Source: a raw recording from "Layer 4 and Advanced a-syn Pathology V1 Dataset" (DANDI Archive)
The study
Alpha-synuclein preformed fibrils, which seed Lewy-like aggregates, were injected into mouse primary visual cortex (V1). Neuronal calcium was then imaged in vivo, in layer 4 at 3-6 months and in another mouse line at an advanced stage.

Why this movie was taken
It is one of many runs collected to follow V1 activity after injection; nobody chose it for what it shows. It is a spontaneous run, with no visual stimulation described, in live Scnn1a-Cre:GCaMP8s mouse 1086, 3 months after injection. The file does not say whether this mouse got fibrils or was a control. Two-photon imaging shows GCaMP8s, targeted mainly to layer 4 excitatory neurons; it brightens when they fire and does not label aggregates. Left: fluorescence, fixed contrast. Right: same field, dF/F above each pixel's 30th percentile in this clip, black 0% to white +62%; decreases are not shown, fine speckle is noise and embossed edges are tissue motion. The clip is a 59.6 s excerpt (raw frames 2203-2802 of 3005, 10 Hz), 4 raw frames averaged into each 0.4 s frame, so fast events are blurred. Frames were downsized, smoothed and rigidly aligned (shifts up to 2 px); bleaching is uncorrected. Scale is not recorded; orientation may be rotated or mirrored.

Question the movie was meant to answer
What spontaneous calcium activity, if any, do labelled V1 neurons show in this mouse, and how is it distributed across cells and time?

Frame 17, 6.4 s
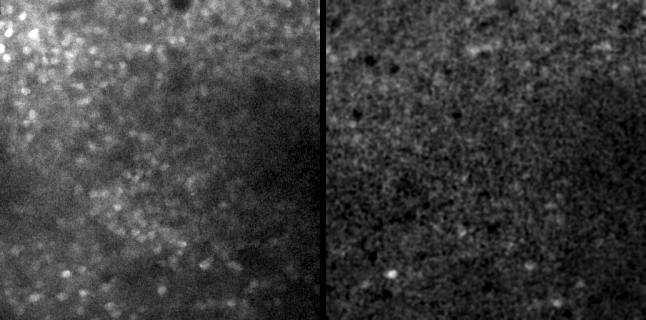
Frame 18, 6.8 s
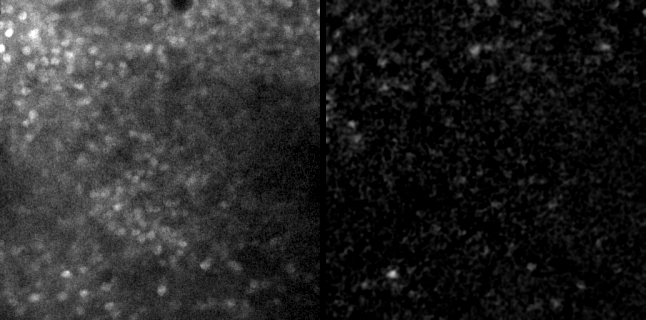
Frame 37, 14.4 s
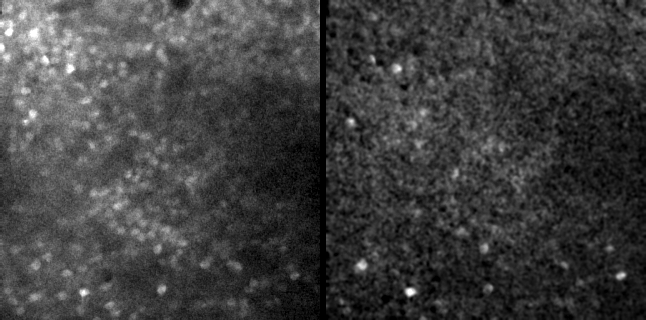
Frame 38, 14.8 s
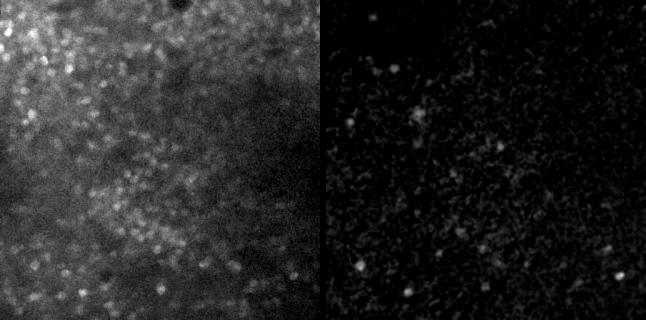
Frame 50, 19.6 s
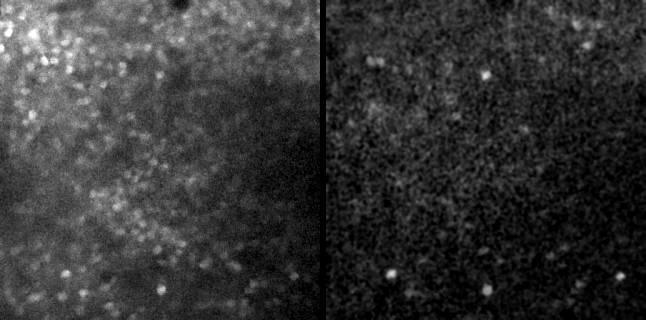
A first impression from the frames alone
Dark holes in the diffuse rises appear to be strongly modulated neurons caught in their silent periods. By eye, the four clearest dark spots in the enlarged upper-left field at 6.4 s match the positions of somata that are bright later: the upper-left cell (23-28 and 31-43 s), its neighbour (23.6 and 42-46 s), a left-side cell (34-44 s) and an upper-central cell (34-42 s). The upper-left cell is a hole again at about 56 s. A lower-centre cell active at 0 and 19.6 s looks like a hole near 34 s, so the relation seems to run in both time directions. The notes call these simply quiet cells. Inference: long bouts may lift each cell's 30th-percentile baseline so silence reads as negative, or these cells may fall to unusually low calcium between bouts, for example through inhibition. Either way, the holes may mark the most bout-prone neurons even when they are silent.

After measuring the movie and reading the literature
Dark holes: mostly resting cells below inflated baselines
Five neurons that look like dark holes when the picture brightens are cells that are bright at other times; four of them are resting near their normal floor and look dark largely because their active periods raised the reference level, while one seems to dip below its usual floor.

The first reader saw dark spots in the activity panel as the field brightened and proposed that they are strongly modulated neurons in silent periods. The matching is right in 5 of 5 named positions: each is a soma that is bright at another time. It is not exclusive: 4 of 12 strong minima in three hole frames lie off any soma.

What does the darkness mean? Two decisive tests could not be run: the full run, and the same cells in a second run, since the other clips of this mouse show other fields. The test that could be run, a lower baseline, gave a mixed answer.

The panel compares each pixel with its own 30th percentile in one minute. A neuron active for most of that minute has a reference above its resting level, by 7-9% in the four upper cells. Their five hole depths are 7-11%, all within about 1.2 noise SD of their own floor. Negatives are clipped to black, so the offset shows only when everything else is lifted. At 6.4 s the lift is a constant 13% of local brightness, which looks like gain rather than neural activity; that cause is inferred.

With a 5th-percentile baseline the upper holes fall below the detection cut and only 19 of 134 dark cell-frames survive. Against this reading, about three quarters of the spatial contrast of three upper cells remains (-3.2 to -3.6 SD), and upper-central also persists with a sliding baseline. A cell at its floor beside tissue above its own could give that, but a little real suppression of upper-central is not excluded.

Do holes mark the most bout-prone neurons? With p30, hole depth predicts activity at another time in 12 of 12 tests in six movies by sign, but this exceeds time-shifted traces in only 3 of 12, so most of it is percentile arithmetic. With p5 the raw relation is near zero or negative (-0.27 to 0.15), yet above its negative null in 4 of 12. In a single frame there is no significant relation. Marking neurons by holes is therefore not supported.

The lower-centre cell differs. Near 34 s it falls 22% while 41 neighbours change by a median of -2.3%, with unchanged width but a centroid shift of about half a pixel. It is one episode in one cell, with no significant population link. A tonic cell falling silent is the simplest account; inhibition and axial drift are untested.

Processing could have produced the main effect: the clip-wide percentile, the one-minute excerpt, zero clipping and uncorrected flicker are all steps of this display. Four-frame averaging could hide fast events but would not make holes. The nearest known result is that silencing reveals the true baseline of active sensory neurons. No new biology is claimed.

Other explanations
1. Active suppression of upper cells below rest (about 8%): against, 0 of 4 is more than 1.2 SD below its own p5 at frame 17. For, upper-central is at its lowest of 150 frames and stays a hole at p5 (ROI -11.5%) and with a sliding baseline, in one frame only.
2. Neuropil rise that spares somata (about 8%): frame 17 rise is proportional to F and somata follow their ring at relative slope 0.90, so a small share is possible.
3. Motion (about 4%): no embossed pairs seen at the holes; axial motion was not measured for the upper cells.
4. Lower-centre cell: fall from tonic firing to silence 60%, active inhibition 15%, axial drift or other 25%. It falls 22% while 41 neighbours within 90 px change by a median -2.3% (2 of 41 fall over 10%); its width is unchanged (4.0 px) but its centroid moves 0.4-0.7 px. Population coupling: r -0.21, p 0.28, sign reverses outside the dip.
5. Saturation: rejected for the holes; it caps only the bright bouts of upper-left and left.

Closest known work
Nearest: PMC11017743 (opened passages). Lidocaine silences spontaneously active sensory neurons and reveals their true, lower calcium baseline. Same: ongoing firing hides the floor. Differs: dorsal root ganglion, drug silencing. 
PMC5823956, FISSA (opened passages): neuropil subtraction can create negative transients; f0 is the 5th percentile of the filtered trace. Differs: subtraction, not p30. 
PMC8643497 (opened passages): fibril-seeded mice, layer 2/3 somatosensory cortex, sliding 8th percentile; passages read do not mention dark cells. 
Left as new: nothing in biology; only the demonstration that this display makes active cells at rest look dark.

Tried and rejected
Not possible here: the full 3005-frame run, matching the same cells in another run, spiking or behaviour. Came out against a simple story: holes do not vanish fully at p5; p30 rho exceeds the shift null in only 3 of 12 tests; p5 rho exceeds it in 4 of 12; sliding-baseline rho is 0.23 (p 0.001). Single-frame hole-versus-activity at p30 gave rho 0.09, -0.04, -0.13 at frames 17, 86, 141. After adjusting for brightness and noise the p30 relation shrinks below 0.1 in 5 of 12 tests. The second deep drop, (237,267) near frame 6, is an off-centre, crowded position that starts dim and brightens later in the clip, so it is not counted as a dip. Near-saturated somata are excluded from the 187 automated ones.

